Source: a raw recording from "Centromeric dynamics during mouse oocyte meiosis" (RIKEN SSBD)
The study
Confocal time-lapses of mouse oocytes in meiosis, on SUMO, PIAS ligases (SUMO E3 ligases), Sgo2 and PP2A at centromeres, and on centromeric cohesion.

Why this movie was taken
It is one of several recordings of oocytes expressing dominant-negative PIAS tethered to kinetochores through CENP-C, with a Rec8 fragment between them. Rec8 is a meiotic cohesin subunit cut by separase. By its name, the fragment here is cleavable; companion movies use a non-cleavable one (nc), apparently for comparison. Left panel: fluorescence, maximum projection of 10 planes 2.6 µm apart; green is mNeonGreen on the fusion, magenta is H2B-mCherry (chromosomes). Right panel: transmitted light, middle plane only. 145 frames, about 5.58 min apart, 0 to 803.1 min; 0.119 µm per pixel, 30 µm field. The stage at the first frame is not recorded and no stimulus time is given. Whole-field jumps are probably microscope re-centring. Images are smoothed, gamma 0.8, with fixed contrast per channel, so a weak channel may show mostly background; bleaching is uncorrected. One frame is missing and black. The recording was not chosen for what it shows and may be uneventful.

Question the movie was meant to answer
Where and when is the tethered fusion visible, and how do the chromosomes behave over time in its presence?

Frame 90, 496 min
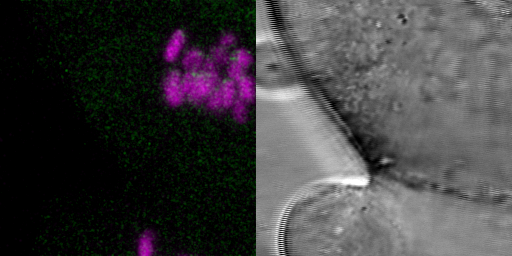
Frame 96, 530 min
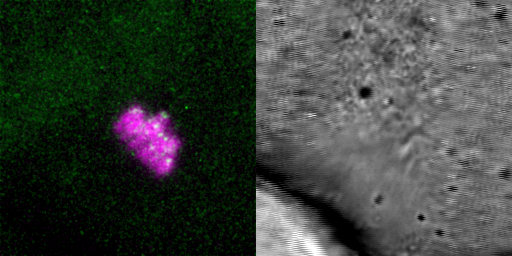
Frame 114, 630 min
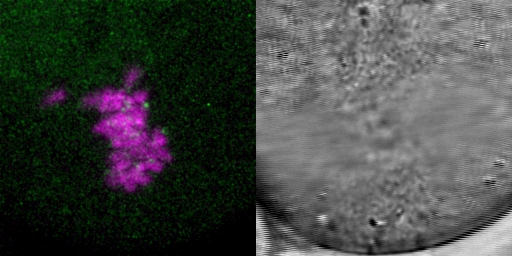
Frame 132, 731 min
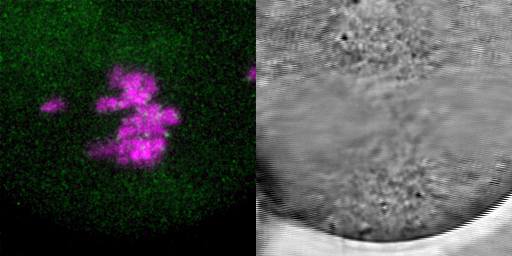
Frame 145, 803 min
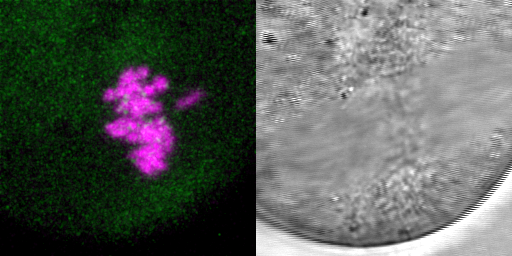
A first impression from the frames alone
The followed meiosis II spindle may lie in a small, strongly curved daughter or bulge rather than in a normal oocyte. Frames: before anaphase (402-480 min) the nearby edge is only gently curved, roughly as expected for an oocyte about 75-80 µm across. From about 630 min the edge beside the second spindle is much more curved; by eye its radius is about 18-22 µm, and a furrow-like notch with another cell body lies beside it until about 708 min. Established: a normal first polar body is small, and it results from a spindle moved to and rotated at the cortex. Here the spindle divided roughly parallel to the nearby cortex. Inference: the division may have been unusually equal, or the microscope followed the set in an oversized polar body. A local cortical bulge over the spindle is also possible. The notes assume the followed cell is the oocyte, but the frames do not establish that. If it is a large polar body, the later alignment failure is in a different cytoplasm and should not be read as ordinary metaphase II. Against this, the cortex on the followed side still looked nearly straight at 496 min, and a section far from the cell's equator would also look more curved.

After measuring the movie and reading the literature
Sideways egg division leaves a more curved cell
In one mouse egg that divided with its spindle lying along the cell surface, the part followed afterwards has a more tightly curved edge than before, but the small field of view cannot show whether the split was unusually equal or which half was followed.

Three tests this idea needs could not be completed. No frame shows a whole daughter, so size is untested. The check for an off-centre section has no positive control: a search of six movies found no clean example of cytoplasm overhanging the imaged edge. There is no oocyte without the fusion, so cause is untested.

What is seen, in 1 oocyte: the edge near the first spindle mostly fits a circle of 31-37 µm radius before and at anaphase. In the last 15 frames the edge near the second spindle fits about 21-23 µm by two criteria. The stronger late curvature is therefore real in the image. When it appeared is unclear, because one criterion gives 28-30 µm and the other about 21 at frames 111-130. The reader's 18-22 µm suits the late frames.

The sets separate almost parallel to the neighbouring cortex in projection, with the midzone about 12 µm below it. One frame later that cortex is notched, and a dark line then runs about 17 µm inward to the image border; it may be membrane or spindle midzone. A similar notch and line are visible in 1 of 5 other movies, L22. Not every division there could be followed.

Which daughter was followed cannot be told. An ordinary small polar body is unlikely, since the cytoplasm fills about 29 x 30 µm with no far border. At frame 90 the departing side is the sharply convex one, which favours the followed side being the larger. Against this, the late radius overlaps that of a first-followed daughter in L31, about 18.5-22.6 µm, so curvature alone does not identify the oocyte. Radii also vary by several µm with the edge criterion.

Processing could contribute. Maximum projection hides spindle tilt in z, transmitted light shows only one plane, smoothing blurs the edge, clipping removes faint green, and re-centring changes which stretch of edge is sampled. The absence of green outside the edge argues against an off-centre section, but weakly.

The record says nothing on daughter size, and the source paper was not found. The nearest paper opened, PMC6168559, describes cortical spindles lying along the surface that furrow early on the near side. Without protrusion they cleave nearly in half, even in untreated oocytes; with one pole anchored they divide unequally. What is left as new is one probable instance in this dataset, and a caution: the later misalignment should not be assumed to happen in a normally sized egg. A wide-field view of this oocyte would settle it.

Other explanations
1. Near-equal division or oversized polar body (about 38%). For: parallel spindle, no protrusion at frame 88, notch one frame later; in PMC6168559 this geometry can give near-symmetrical cleavage. If spherical, R 33 to 21-23 µm means about 26-34% of the original volume, an assumption-heavy figure. Overlap with L31's daughter fits too. Against: similar spindles can still divide unequally (its Fig 8f, n=13); the departing side is the more sharply convex.
2. Off-centre or changing section through the cell (about 15%). Against: no green overhang; but clipping and the lack of a positive control leave it open.
3. Ordinary small polar body (about 5%). Against: cytoplasm at least 29 x 30 µm with no far border. L31's followed daughter is itself about 28 µm across with its left border out of view, so it is not a model of an ordinary polar body.
4. Effect of the PIAS fusion: untested; no control oocytes without the fusion, and similar notch geometry in only 1 of 5 other movies.

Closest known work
Nearest, opened: PMC6168559. In mouse oocytes, cortical non-perpendicular spindles (mean midzone-to-cortex 7.1 µm, n=14) furrow about 10 min earlier and only on the near side when off-centre (n=11); without protrusion cleavage is near-symmetrical (Fig 8d), with one pole anchored it is asymmetric (Fig 8f, n=13). The panels are untreated oocytes. Same: parallel spindle, quick near-side notch. Differs: about 12 µm here, tethered fusion present, outcome unseen. Left as new: only an instance in this dataset, and the caution about later alignment.
PMC7341875 (opened): Nampt or Mos depletion gives deep furrows and large polar bodies; one-sided in over a third of Mos-depleted. Differs: a depletion.
PMC3256179 (opened): raised cAMP gives two similar daughters from central chromosomes. Differs: the spindle here is near the cortex.
PMC8448345 and PMC12302563: search abstracts only.

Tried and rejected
First automatic tracing locked on interior texture. Edge criteria disagree by up to about 12 µm on a single frame (L22 frame 97: 39.5 seeded, 36.7 first trace, 27.9 dark band), and L36 frame 140 gave 36.9 or 30.1, so differences between movies of a few µm are not claimed. My earlier argument that L31 shows a small daughter with most of its outline visible was withdrawn: its left border is out of view and its radius overlaps the main movie. My earlier claim of a gradual rise in curvature was withdrawn: the dark-band scan is flat. Positive control for green overhang sought and not found. Similar H2B areas at frame 88 say nothing about cell size.

